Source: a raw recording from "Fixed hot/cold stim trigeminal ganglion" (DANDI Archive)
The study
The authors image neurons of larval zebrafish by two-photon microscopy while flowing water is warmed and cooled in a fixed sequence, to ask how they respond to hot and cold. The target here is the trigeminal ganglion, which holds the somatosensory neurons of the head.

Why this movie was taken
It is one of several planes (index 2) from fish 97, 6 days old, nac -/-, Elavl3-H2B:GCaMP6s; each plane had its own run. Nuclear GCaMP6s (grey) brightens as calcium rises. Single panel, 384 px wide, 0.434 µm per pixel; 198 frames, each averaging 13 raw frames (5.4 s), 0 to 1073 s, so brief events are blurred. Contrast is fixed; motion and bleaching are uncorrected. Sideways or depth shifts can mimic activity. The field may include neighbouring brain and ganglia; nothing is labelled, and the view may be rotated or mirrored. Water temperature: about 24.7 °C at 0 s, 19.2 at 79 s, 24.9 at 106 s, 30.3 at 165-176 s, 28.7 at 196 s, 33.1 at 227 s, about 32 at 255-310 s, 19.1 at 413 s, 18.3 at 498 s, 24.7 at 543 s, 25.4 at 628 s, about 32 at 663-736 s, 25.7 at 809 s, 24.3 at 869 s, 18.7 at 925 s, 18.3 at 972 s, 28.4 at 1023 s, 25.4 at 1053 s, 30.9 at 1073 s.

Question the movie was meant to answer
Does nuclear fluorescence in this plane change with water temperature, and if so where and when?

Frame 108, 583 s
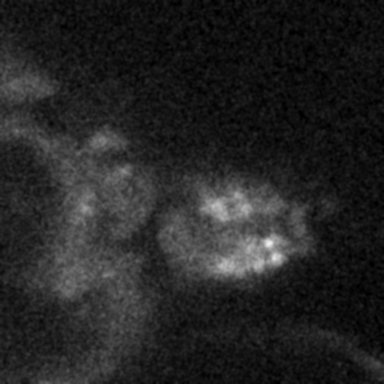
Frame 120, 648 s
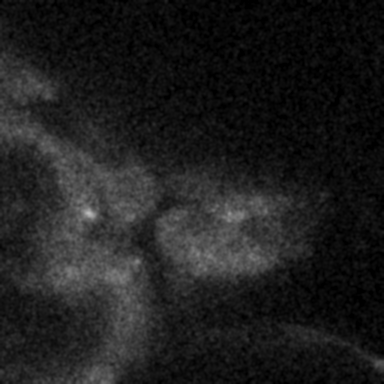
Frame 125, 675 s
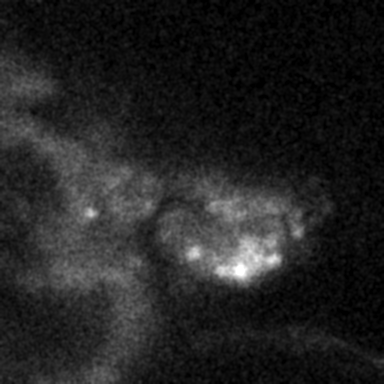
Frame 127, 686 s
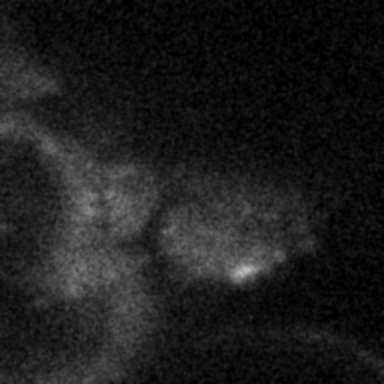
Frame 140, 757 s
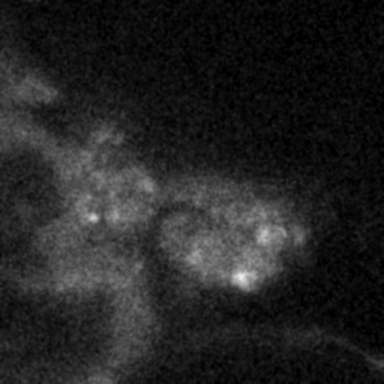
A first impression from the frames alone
At about 25 °C the outside group is dim after cold but bright after heat. Seen: the group is dim from 550 to 643 s, when water has returned from 18 °C to about 25 °C. It is clearly bright at 855 s, when water has come down from 32 °C to between 25.7 and 24.3 °C, and is weaker again by 888 s. The smaller cluster is likewise brighter at 822-893 s than at 550-643 s. Inference: slow reporter decay alone predicts the opposite order, because signal left from cold should make the earlier period brighter. The cells may therefore shift their set point with thermal history. A steep threshold just below 24.7 °C is the main alternative.

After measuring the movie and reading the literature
Fish cold cells differ at one temperature
In one larval zebrafish, a group of cold-responsive nuclei was nearly dark at about 25 °C after a cold spell but partly bright at the same temperature on the way down from heat, clearly in three of four imaging planes; whether the cells remember past temperature or respond to cooling itself is not settled.

The decisive test, a long hold at exactly 25 °C after each extreme, cannot be run on this fixed protocol. Whether these cells shift their set point is therefore open.

What is seen: a compact group of nuclei at the upper left brightens in every cold episode and is dark in heat. At 25.05-25.45 °C it measures 0.117 after cold and 0.182 after heat in this plane, against a cold peak near 0.5. The same holds in z0 (0.141 v 0.188) and z3 (0.135 v 0.180), with a rise above the preceding hot value. In z4 the numbers differ in the same direction, but the group was already 0.130 in heat and did not rise, so it is not a clean repeat. The claim is thus three of four planes in one fish. All eight spot measurements in the group agree, though cells may recur between planes.

Ordinary explanations: a fixed threshold with reporter lag predicts the opposite order, and fits of that kind fail in all three clean planes; letting the fish lead the thermometer by 40 s costs much of the fit. Focus drift is real, especially in the main plane after about 840 s. But main frames at 817-828 s match an after-cold frame at 0.94-0.95 and z3 frames at 0.96, and the group is still brighter. In z0 the match is poorer. Averaging, smoothing and excerpting cannot create the order.

Does history or direction matter? Two coolings share nearly the same last 17 seconds, one after long heat and one after brief warmth that followed cold. Main and z0 are brighter after long heat (0.147 v 0.114; 0.136 v 0.112), but z3 is not (0.149 v 0.160). These are single frames. Fitted set-point models gain little or nothing over static ones. Some individual cells look like rate detectors (fish 79), and one main nucleus shows the reverse order.

Parts of the first reading fall away. The dip at 888 s is confined to this plane. The smaller cluster is already bright at 27-29 °C and fades toward 25 °C, so it is a different behaviour. Among cold-on peaks in other fish, fish 79 favours after-heat 13 to 4 of 20, and fish 80 is inconclusive, 8 to 6 of 16.

The nearest known work opened, PMC4591370, describes silence on rewarming and hysteresis in mouse cold endings, with TRPM8 desensitisation as the model's cause. The zebrafish result is best filed as a new case of such adapting or dynamic cold receptors; no channel was tested. The record holds no results, and no associated paper was found.

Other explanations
1) Steep fixed threshold plus reporter lag (about 8%). For: the 855 s value is at 24.6 °C. Against: wrong order at matched temperature in main, z0 and z3; main is 0.144-0.156 at 24.4-24.5 °C after brief cold (131-136 s) v 0.237 at 24.5 °C, 861 s. z0 does not show this second contrast (0.19-0.20 v 0.194, still decaying), nor strongly z3 (0.17 v 0.205).
2) Thermometer lagging the fish (about 6%). Probe position unknown. Leads to 30 s keep the wrong order in main and z0; in z4 a 30 s lead and in z0, main and z4 a 30-40 s lead bring the order near or right, but R2 falls, to 0.79-0.80 at 40 s.
3) Focus or sideways shift (about 10% as the whole). For: temperature-linked drift; z0's best after-cold focus match for 817-828 s is only 0.83-0.85. Against: in main, 817-828 s frames match an after-cold frame at 0.94-0.95, as well as after-cold frames match each other (median 0.864), yet 0.159-0.176 v 0.119; in z3 matches are 0.96 through 861 s, yet up to 0.213 v 0.140. The match uses brain tissue, not the group itself, so local tilt is not excluded.
4) Cooling-rate response. Seen in individual cells, e.g. fish 79 at (184,248). For the outside group, the 1051 s cooling gave no rise in main (0.114, baseline 0.115) or z0 (0.112, 0.107), against pure fast rate detection; z3 rose slightly (0.145 to 0.160). Slower rate integration remains possible.
5) Lasting activity from cold: one main nucleus (214,235) does the reverse, 0.424 after cold v 0.207.

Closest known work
PMC4591370 (opened; the nearest): model with recordings of mouse corneal cold nerve endings. Same: firing on cooling, silence on rewarming, hysteresis from slow TRPM8 desensitisation, with desensitised endings firing only at lower temperatures. Differs: mouse nerve endings near 34 °C. Left as new: a matched-temperature after-cold v after-heat difference in zebrafish nuclei over minutes.
Not opened, abstracts only: PMC7153793 (TRPM8 adaptation and phosphoinositides); PMC7352406 (PKC and TRPM8 in trigeminal cold neurons); PMC9889708 (TRPM8 cold responses in Xenopus tadpoles); PMC8197303 (zebrafish GCaMP6s heat stress). None of these abstracts describes the history comparison.

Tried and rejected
Could the processing have made it? Averaging 13 frames (5.4 s) blurs brief events but cannot reverse periods minutes apart; there is no projection; the whole run was used, not an excerpt; no pixels were clipped in either window; smoothing and gamma are constant over time. Single-plane imaging is the real weakness (focus).
Models: static with symmetric or asymmetric lag, leads to 40 s, derivative, phasic cooling and moving set point; none fits every window. Adding rate terms did not improve main or z3 over the static asymmetric-lag model. Depth comparisons with z4's image were discarded because its alignment failed (52,50 px). Bleaching is opposite in sign. z4 was withdrawn as a clean repeat, fish 80 was not accepted, and the small-cluster parallel was rejected.

